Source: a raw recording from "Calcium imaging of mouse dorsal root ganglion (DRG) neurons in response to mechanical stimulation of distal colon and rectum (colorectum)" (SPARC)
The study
Mouse colorectum, spinal nerves and T12 to S1 DRGs are kept alive together ex vivo in warm Krebs solution. The colorectum is stimulated mechanically (distension, mucosal shear), then with chemicals, to characterise colorectal afferents and map their cell bodies across ganglia.

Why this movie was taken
It is one of many routine recordings, not chosen for its content, so it may be uneventful. It shows the S1 ganglion of mouse 20201006 (saline group). The file name gives graded colorectal distension (15 to 60 mmHg steps); onset times are not recorded. VGLUT2 sensory neurons express GCaMP6f (brighter when calcium rises); only a small share of a ganglion's neurons serve the colon. Left: widefield fluorescence, reduced in size. Right: the same field aligned, each spot's rise over baseline relative to its surroundings (black none, white 9%), lightly smoothed in space and time. The right panel hides field-wide changes; focus shifts, movement or debris can light it up, and rings or crescents there during tissue shifts are probably dust. One frame in 7 of 1225 was kept (175), so brief events can be missed. No time stamps; complete recordings of this series last about 30 to 35 s. Scale unknown.

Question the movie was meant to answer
Do any neurons in this ganglion change calcium during colorectal distension, and if so which, when and for how long?

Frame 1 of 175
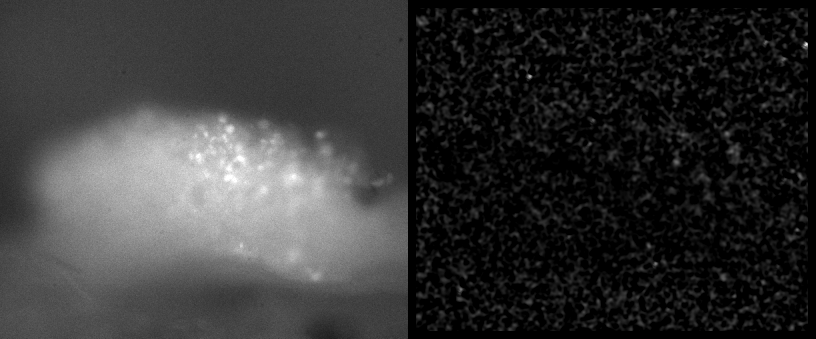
This S1 ganglion holds the cell bodies of sensory neurons whose single axon splits, one branch running to peripheral tissue and the other toward the spinal cord. In mouse, S1 is one of the ganglia supplying the colorectum through the pelvic nerve, though sparsely: in related work it held about 8% of the lumbosacral colorectal afferents recorded (PMC6513768). From other work, stretching the gut wall opens mechanosensitive channels in afferent endings. Spikes then travel up the axon and, where they invade the soma, open voltage-gated calcium channels, so GCaMP6f brightens within a fraction of a second and fades after firing stops. Graded distension therefore asks which few somata serve stretch-sensitive endings, at what threshold, and whether they fire briefly or throughout the stimulus.

At the start, a few neurons already sit about 2% above their own baseline: several somata at the thinly populated end of the marginal cluster, one on the opposite edge and one within the cluster. One frame cannot show a rise, so this could be calcium left from earlier firing, or a difference in focus. The brightness of the many other round somata reflects steady indicator level, resting calcium and depth, and does not identify colonic neurons; a few could be injured cells. The hazy remainder is probably deeper neurons and axons, so silence there is less informative. The stimulus has probably not begun, because in other recordings of this ganglion the tissue lies still for the first second or more.

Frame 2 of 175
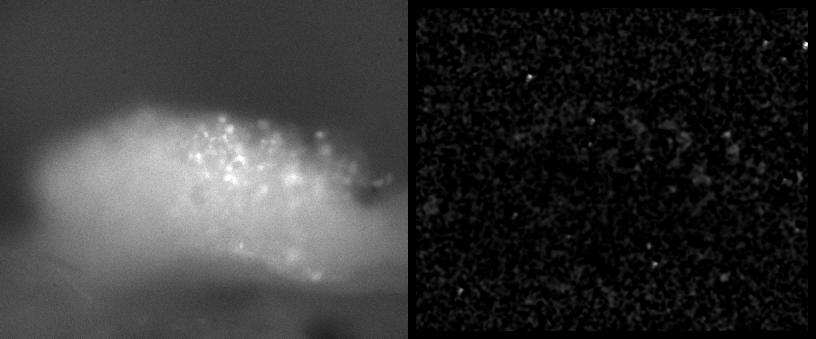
No neuron raises its calcium over this interval of roughly 0.2 s. The faint patches over somata at the thinly populated end of the marginal cluster and on the opposite edge hold at about 2% above baseline, above the speckle but not growing. One soma within the cluster drops by about half, as a neuron would when calcium from a few earlier spikes is being cleared, although one noisy frame could mimic this. GCaMP6f can brighten within this time when a soma fires a burst, so a strong, synchronous response would probably have begun to show. Weak firing, or activity in deep, blurred cells, could still be missed.

The sharpest signals are tiny specks, some in the bath beyond the ganglion where there are no neurons, so they are fixed dust rather than calcium. The ganglion itself does not move here, so nothing yet suggests a pull from the colorectum along the nerve.

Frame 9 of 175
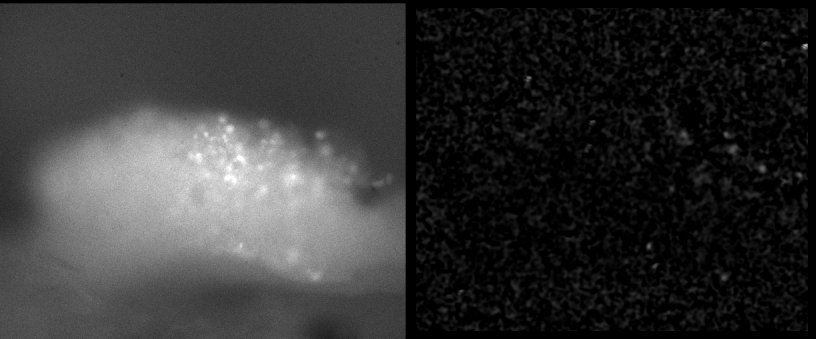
No neuron shows a new, growing calcium response over these roughly 1.3 s. Several somata along the thinly populated end of the marginal cluster, plus one on the opposite edge, stay about 2 to 2.7% above baseline until the ganglion moves near the end, when the outermost dims. A soma driven by a sustained burst would be expected to climb over several frames, because GCaMP6f accumulates signal faster than it clears. One more marginal soma looks brighter in the last frame, but it needs to persist. Bright, sharp-edged somata are the ones most affected by a change of position or focus.

The ganglion shifts abruptly near the end and stays displaced. This is probably the colorectum pulling on it through the nerve as the first, gentlest pressure step begins: two other recordings of this ganglion shift at the same moment, which drift or bath flow would not explain, and ganglia from other animals also move in held steps when the gut is distended. The stimulus is therefore probably on from about 1.4 s, so far without recruiting a visible soma.

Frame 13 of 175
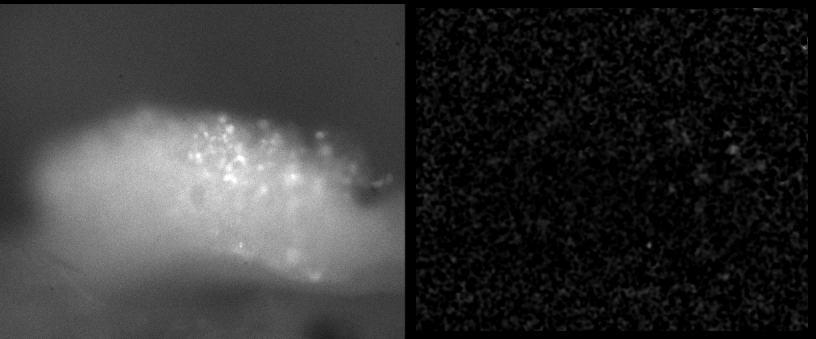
No neuron mounts a calcium response over this interval of roughly 0.7 s, although the ganglion stays displaced as if the first distension step is being held. The marginal soma nearest the sparse end of the cluster dims, and a neighbour and the soma on the opposite edge dim with it. One soma beside them keeps a patch of about 2.4% and does not climb, as it probably would if distension were driving strong, sustained firing.

A few spikes followed by calcium clearance could produce a small fade like this. However, neurons on opposite edges dim together just after the ganglion has moved, with the empty strip along one border still widening slightly, so a change in position or focus is the likelier cause. The persistent soma was already at this level before the ganglion moved, so it is not a responder to this step. If the step is the gentlest, about 15 mmHg, it has recruited none of the neurons in focus.

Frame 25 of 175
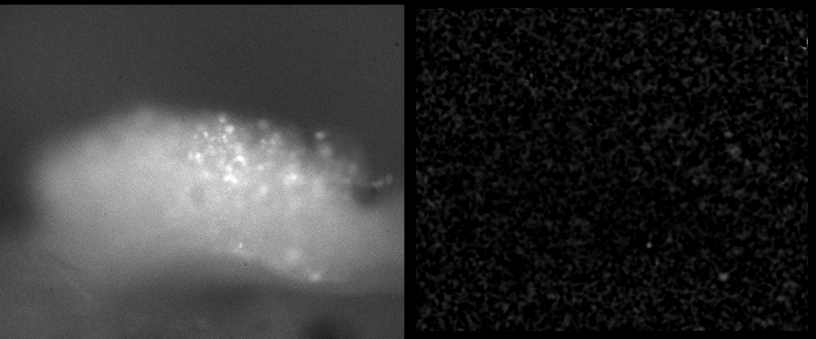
No neuron mounts a sustained calcium response over these roughly 2.2 s, while the ganglion stays displaced as though the first distension step is still held, so this step does not strongly drive the somata in focus. The soma flagged as persistent weakens gradually. A steadily firing stretch afferent would probably have held or built its GCaMP6f signal. Its immediate neighbour becomes slightly brighter midway and fades again, while the soma on the opposite edge dims and then returns.

A faint, blurred patch also appears late in the hazy tissue beyond the cluster's dense end, reaching about 1.2% and fading within roughly 0.8 s. It could be a few spikes in a deeper neuron, but it is close to the noise. The other changes follow no shared time course. They could be occasional spikes in separate neurons, but they fall on somata that were already bright and sharp-edged, where slight movement or focus change has most effect. None yet qualifies as a colorectal responder.

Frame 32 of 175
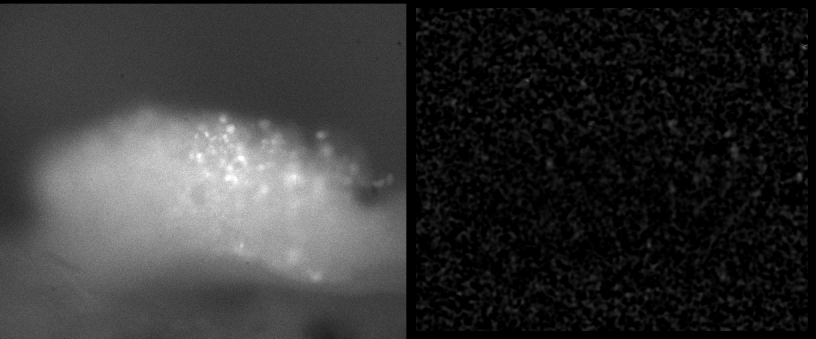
One neuron in the middle of the marginal cluster probably fires a few spikes about halfway through these roughly 1.3 s: its signal climbs to about 1.7% and fades again within about 0.8 s, as small calcium entries followed by clearance would produce. The ganglion is still displaced at that moment, so the first distension step is probably on, but so small and brief a rise late in a held stretch does not mark a stretch response. The opposite-edge soma fades by about half and stays low, while the pair at the sparse end of the marginal cluster only flickers weakly.

Near the end the ganglion relaxes part of the way toward its starting position, probably as the first step is released after about 5 s. In the same frames, a blurred patch begins to rise in the hazy tissue beyond the cluster's dense end, with a weaker one near the cluster's far tip. The first could be a deeper neuron starting to fire, although movement or noise is possible unless it persists and climbs. No soma has followed the first step.

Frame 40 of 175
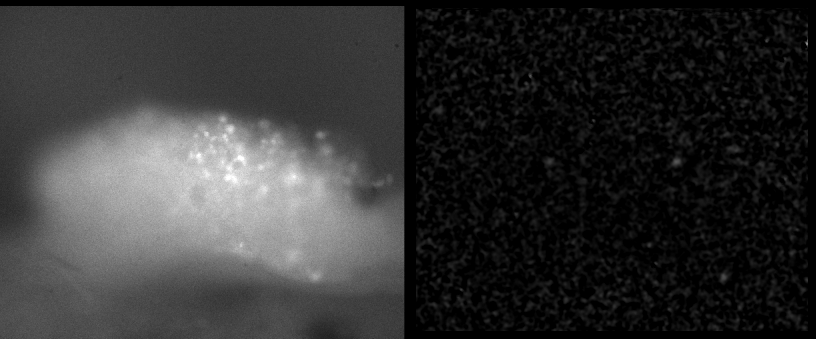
One neuron in the middle of the marginal cluster fires. Its spot is near speckle, then jumps to about 2.7% within roughly 0.4 s and slips only slightly by the last frame. A burst reaching the soma could produce this quick GCaMP6f rise, with spikes then continuing often enough to offset clearance. The jump begins about 0.6 s before the ganglion is pulled away again in the last frame, so neither that movement nor the second distension step it probably marks started it. Firing in the pause between two stretches points to spontaneous activity. Another recording of this ganglion supports this: at a different focus, the same soma bursts repeatedly with no fixed relation to the ganglion's steps.

The blurred patch beyond the cluster's dense end peaks at about 1.5%, fades within about half a second and starts to return in the last two frames. A deeper neuron firing brief, repeated bursts would do this. No soma yet rises and falls with the ganglion's steps.

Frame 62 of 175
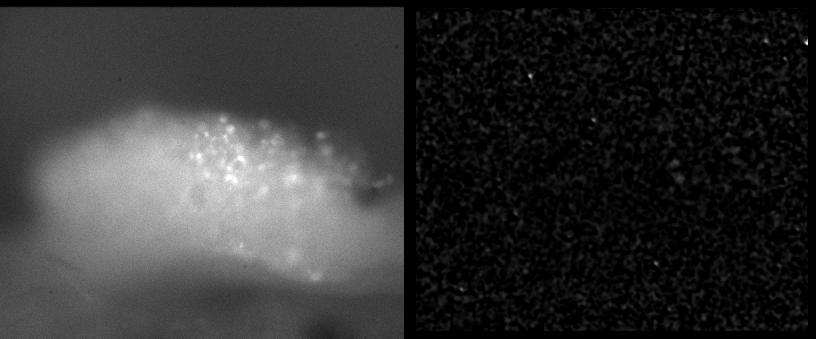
The neuron in the middle of the marginal cluster keeps its calcium raised for most of these roughly 4 s. Its signal stays at about 1.5 to 3%, peaks near 3.3% shortly before the end, then falls by half in about 0.6 s. Continued low-rate spiking, with each calcium entry nearly balanced by clearance, would give such a plateau. The ganglion is held displaced throughout, probably by the second distension step, but the neuron was already active before that pull and starts to fall before it ends, so the overlap does not show that stretch drives it.

The deeper neuron beyond the dense end brightens briefly at the start and is quiet within about 0.6 s. A second blurred patch a little deeper in that haze then appears midway for over a second, probably a different neuron. The soma on the opposite edge stays faint, and a small spot near the other end of that sparse row lights for about 0.8 s late on. These signals come and go separately while the ganglion stays still, which fits individual firing better than movement. The bright specks that persist include one over dust in the bath, so they do not report calcium.

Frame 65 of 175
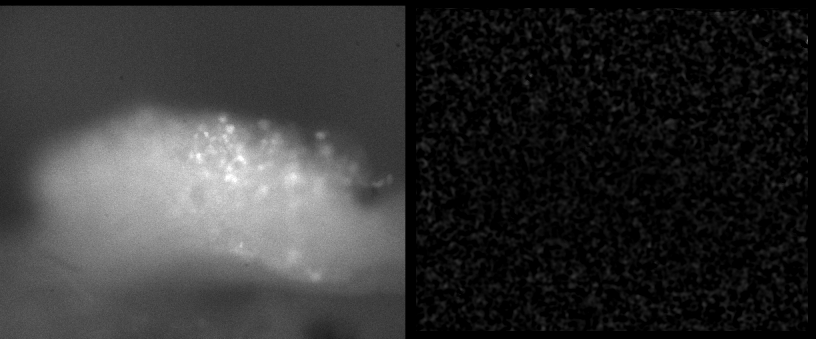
The neuron in the middle of the marginal cluster ends a period of raised calcium that lasted about 5 s, falling close to baseline over roughly 0.6 s, and no other soma takes over. Slower or interrupted spiking followed by calcium clearance would end it this way. The fall is nearly complete before the ganglion starts back toward its starting position in the last frame, so neither the movement nor the release of pressure that it probably marks caused it. A neuron held active by stretch would be expected to keep firing until the release.

The tiny specks outlast the soma's signal by a frame or two, then nearly all vanish together as the ganglion moves back. Their dependence on position confirms them as fixed dust rather than neuronal calcium. The second distension step therefore passes without a soma that starts and stops with it.

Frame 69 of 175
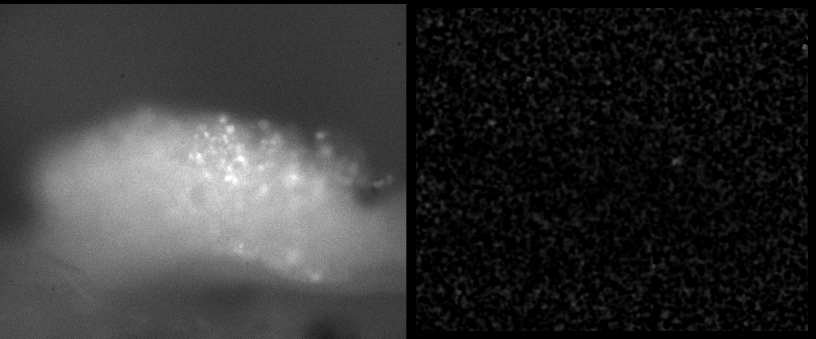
The neuron in the middle of the marginal cluster fires again: its spot returns to about 1.6% within one frame and holds near 1.7% for the rest of this roughly 0.7 s. Low-rate spiking could do this, with each small calcium entry roughly balanced by clearance. The spot reappears as the ganglion finishes moving back toward its starting position, so a change of focus has to be considered. Against that, the same soma was active while the ganglion was displaced, whereas most dust specks stay dark now, so its signal does not depend on one position.

The ganglion is relaxed here, probably in the pause between two distension steps, so this firing needs no stretch and is more likely to be spontaneous. The hazy tissue beyond the cluster's dense end shows nothing distinguishable from speckle, and the other somata in focus remain quiet.

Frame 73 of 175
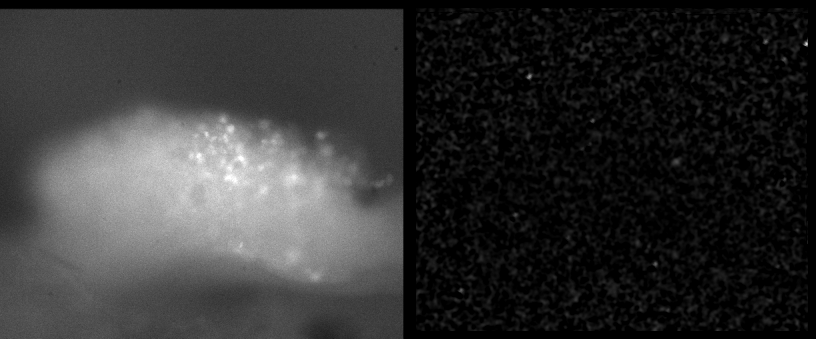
The candidate neuron in the middle of the marginal cluster probably keeps spiking at a low rate: its signal holds at about 1.8 to 2.2% for this roughly 0.7 s and is only slightly dimmer in the final frame. Small calcium entries balanced by clearance would give such a plateau. In the last frame the ganglion is pulled abruptly, farther than before, probably as the third and stronger distension step begins. The neuron neither jumps nor vanishes with that pull, so its signal is unlikely to be a movement effect, and strong stretch-driven firing would probably have made it climb, although one frame is too short to exclude a response.

The hazy tissue beyond the dense end stays near speckle. A faint spot on the sparse, opposite edge strengthens slightly before the pull and is close to the noise. The sharp specks that appear with the shift, including over dust in the bath, are not neurons. No other soma joins in, so there is no sign of distension recruiting a group of afferents.

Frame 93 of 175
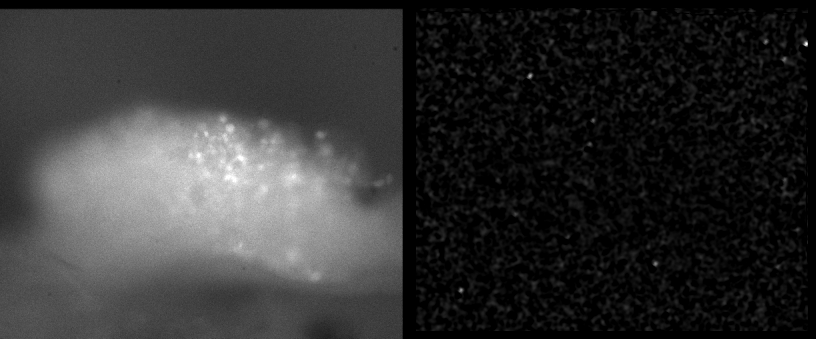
A neuron deep in the hazy tissue beyond the dense end of the marginal cluster probably fires a burst, giving the most convincing transient so far. A blurred, soma-sized patch flickers at about 1.5%, then climbs to about 3% within roughly 0.6 s and fades to speckle, lasting over 2 s in all. Repeated spikes would load calcium faster than the cell clears it, and the decline would follow once firing slowed or stopped. Out-of-focus light probably dilutes the rise.

The ganglion is held displaced throughout and the dust specks stay lit through the patch's rise and fall, so a change of position explains it poorly. The burst begins soon after the pull that probably marks the third distension step, so a brief, stretch-onset discharge is possible. But this cell has also brightened when the ganglion was relaxed, and it falls silent while the stretch appears to be held, so intermittent spontaneous firing fits at least as well. The mid-cluster neuron sinks as the deeper cell peaks, flickers weakly and is quiet by the end, and a spot on the opposite edge shows two weak, brief rises. They do not follow one another or the step.

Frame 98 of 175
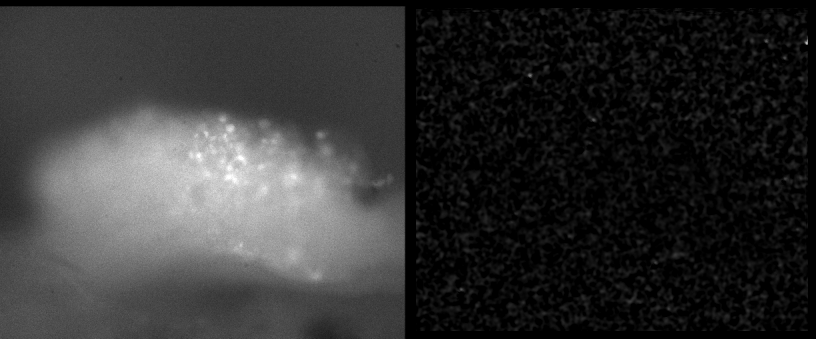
A neuron in the hazy tissue beyond the dense end of the marginal cluster, probably the one that fired before, gives another brief calcium transient. A blurred, soma-sized patch emerges from the speckle, peaks near 2% within about 0.4 s, then weakens and is nearly gone by the end, lasting about a second in all. A few spikes could open enough calcium channels to cause this small rise, with clearance returning the cell to baseline. The rise is shorter and smaller than the earlier one, so fewer spikes are likely, although blur also dilutes it.

The dust specks stay lit while the patch rises and begins to fade, then dim as the ganglion moves back in the last frame, probably as the third distension step is released. The shift therefore did not start the event, though it could have hastened its disappearance. If this is the same neuron, it fires intermittently rather than throughout a held stretch, and this late burst does not coincide with a change in pressure, which favours spontaneous activity. The in-focus somata stay quiet.

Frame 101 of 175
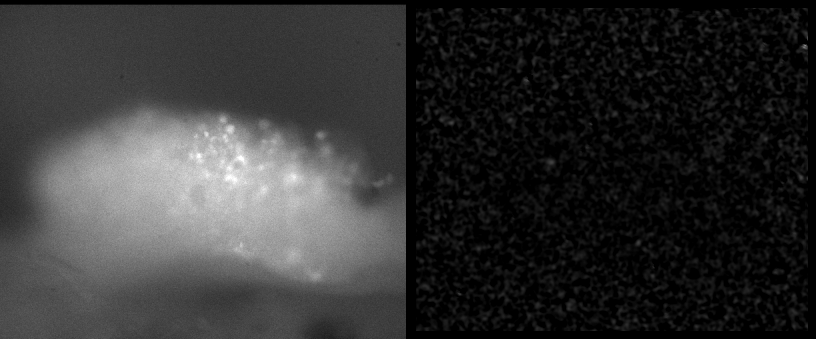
A neuron in the hazy tissue beyond the dense end of the marginal cluster is probably starting another calcium rise, one of several if all come from the same cell. A blurred, soma-sized patch grows from about 0.8% to 1.4% over these roughly 0.6 s. A few new spikes, with calcium entering faster than the cell clears it, could do this. The rise is still small.

This rise begins as the ganglion finishes relaxing, probably just after the third distension step is released, and after most dust specks have faded. The cell's previous burst came while the ganglion was displaced, so the signal does not depend on one tissue position or on stretch, which favours intermittent firing over movement, although a local focus change remains possible.

A weak spot of about 1% also appears over the sparse row of somata on the opposite edge and needs to persist. Other in-focus somata stay quiet, and no soma switches on or off with the release.

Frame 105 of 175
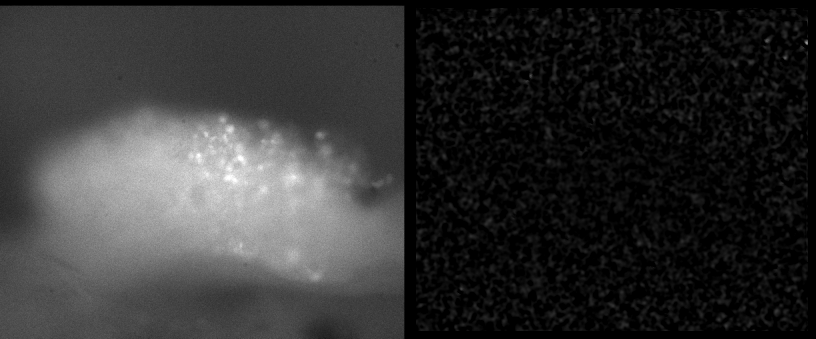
The neuron in the hazy tissue beyond the marginal cluster's dense end completes another brief calcium transient. Its blurred patch peaks near 1.6%, is weaker by the second frame, and is close to speckle by the fourth, lasting about 1.2 s in all. A few spikes followed by calcium clearance would fit, and the timing, while the ganglion is relaxed, argues against stretch as the cause.

The spot on the opposite edge does persist: it holds at about 1.4% for two frames, then weakens. A second neuron may therefore have fired briefly, although the signal is small and temporal smoothing can stretch a short fluctuation. The offset between the two peaks makes one shared focus change less likely, without excluding it.

Both signals weaken before the ganglion starts to move again in the last frame and relights the dust specks, so that shift did not end them. Two weak, brief signals in what is probably the pause between distension steps look more like background firing than recruitment by the gut.

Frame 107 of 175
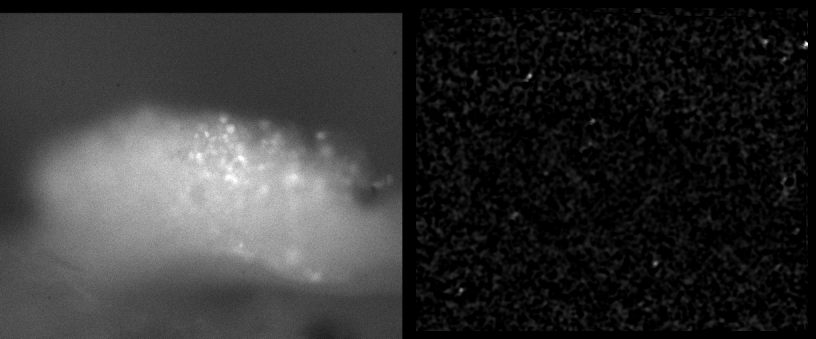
No neuron shows a new calcium transient in the roughly 0.4 s after the ganglion is pulled farther than at any time before, probably as the strongest distension step, about 60 mmHg, begins. The bright somata of the marginal cluster and opposite edge stay at speckle level, so the two brief signals just before have not resumed. A low-threshold stretch afferent, or one activated by painful pressure, might have started to brighten by now, but two frames are too few to exclude a slower rise.

What appears instead follows the movement. Sharp specks brighten, several over dark dust in the bath and on the ganglion, and a partial ring forms around the dark object near the cluster's far tip. A small spot in the hazy tissue beyond the dense end appears with them. It is compact and slanted like the dust specks, unlike the broader, blurred patches of the deep neuron, so it is probably also a movement artefact.

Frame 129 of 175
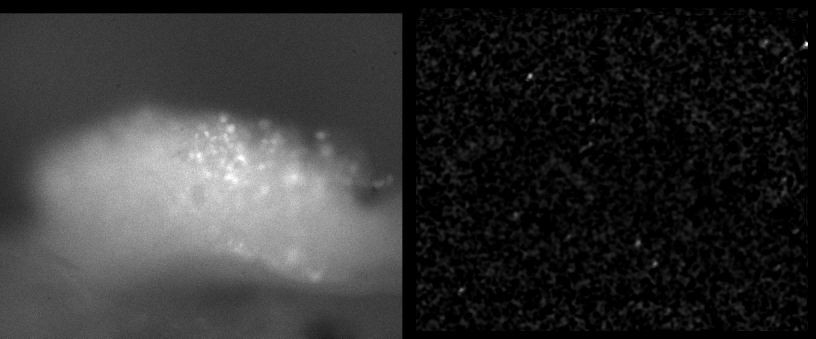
A neuron at or beside the sparse row of somata on the opposite edge probably fires in the second half of these roughly 4 s. A compact, soma-sized spot emerges from the speckle, climbs to about 2% over roughly a second, dips only to about 1.5%, and is near 1.9% again in the last frame. Low-rate spiking, briefly slowed, could do this. The ganglion makes no visible shift as the spot appears, though noise or local tilt remains possible. It is probably the neuron that brightened briefly on this edge before.

The ganglion is held at its largest displacement throughout, so the strongest distension step is probably on. The spot starts about 2 s into that stretch, and the cell has also brightened when the ganglion was relaxed, so it is not clearly stretch-driven. A faint patch of about 1.2% also appears in the last three frames in the haze between the marginal cluster and the opposite edge; it is close to the noise. The deep neuron shows no clear new burst, the marginal cluster stays quiet, and the small slanted spot in the haze wavers like the dust specks.

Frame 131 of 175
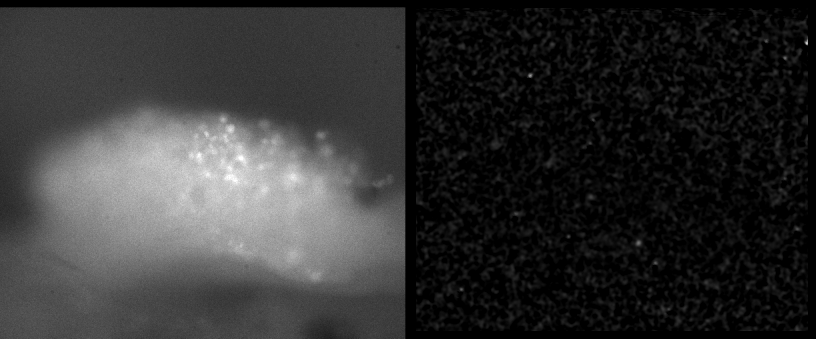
The neuron at the sparse, opposite edge of the ganglion may still be firing. Its compact spot holds at about 2% for roughly 0.4 s while the ganglion swings back toward its starting position, probably as the strongest distension step is released, and most of the sharp specks, including those over dust, shrink or dim. A signal made only by displacement should probably have weakened with them, so calcium becomes more credible here, although a local focus change remains possible. Low-rate spiking, with each small calcium entry balanced by clearance, could produce this plateau, and its survival into the release argues against tension as the drive.

Two blurred patches, one in the haze beyond the cluster's dense end and one between the cluster and the opposite edge, reach about 1.2 to 1.6%. They could be deeper neurons, but need to build. The marginal cluster remains quiet, so the last and largest pull ends without recruiting a group of afferents.

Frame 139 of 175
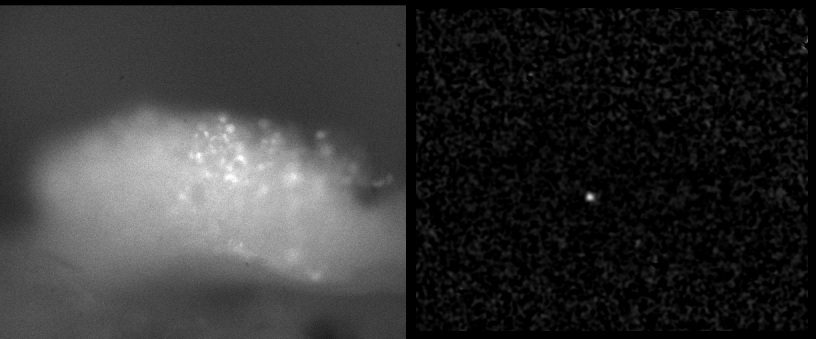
A neuron in the hazy tissue between the marginal cluster and the opposite edge fires in what is now the clearest calcium response of the recording. Its soma, barely visible before, becomes a distinct bright spot in the fluorescence image too, and its relative rise nears the top of the 9% scale. The signal emerges at about frame 135 and climbs for roughly 0.8 s without yet falling, so calcium is probably still entering faster than the cell clears it, as in a sustained burst. The ganglion is almost still and dust specks are dim, so movement explains this poorly.

The rise begins about 0.8 s after the ganglion has been let back from its largest displacement, so it probably follows the release of the strongest distension step rather than the stretch itself. A faint patch lay on this same soma late in that stretch but sank to speckle first, so it may not mark the onset. A direct stretch response would be expected while tension was high. Firing set off by release, emptying or a delayed effect of strong distension is possible, and so is spontaneous firing or input from another tissue. The opposite-edge spot fades over the first 0.8 s and returns only faintly.

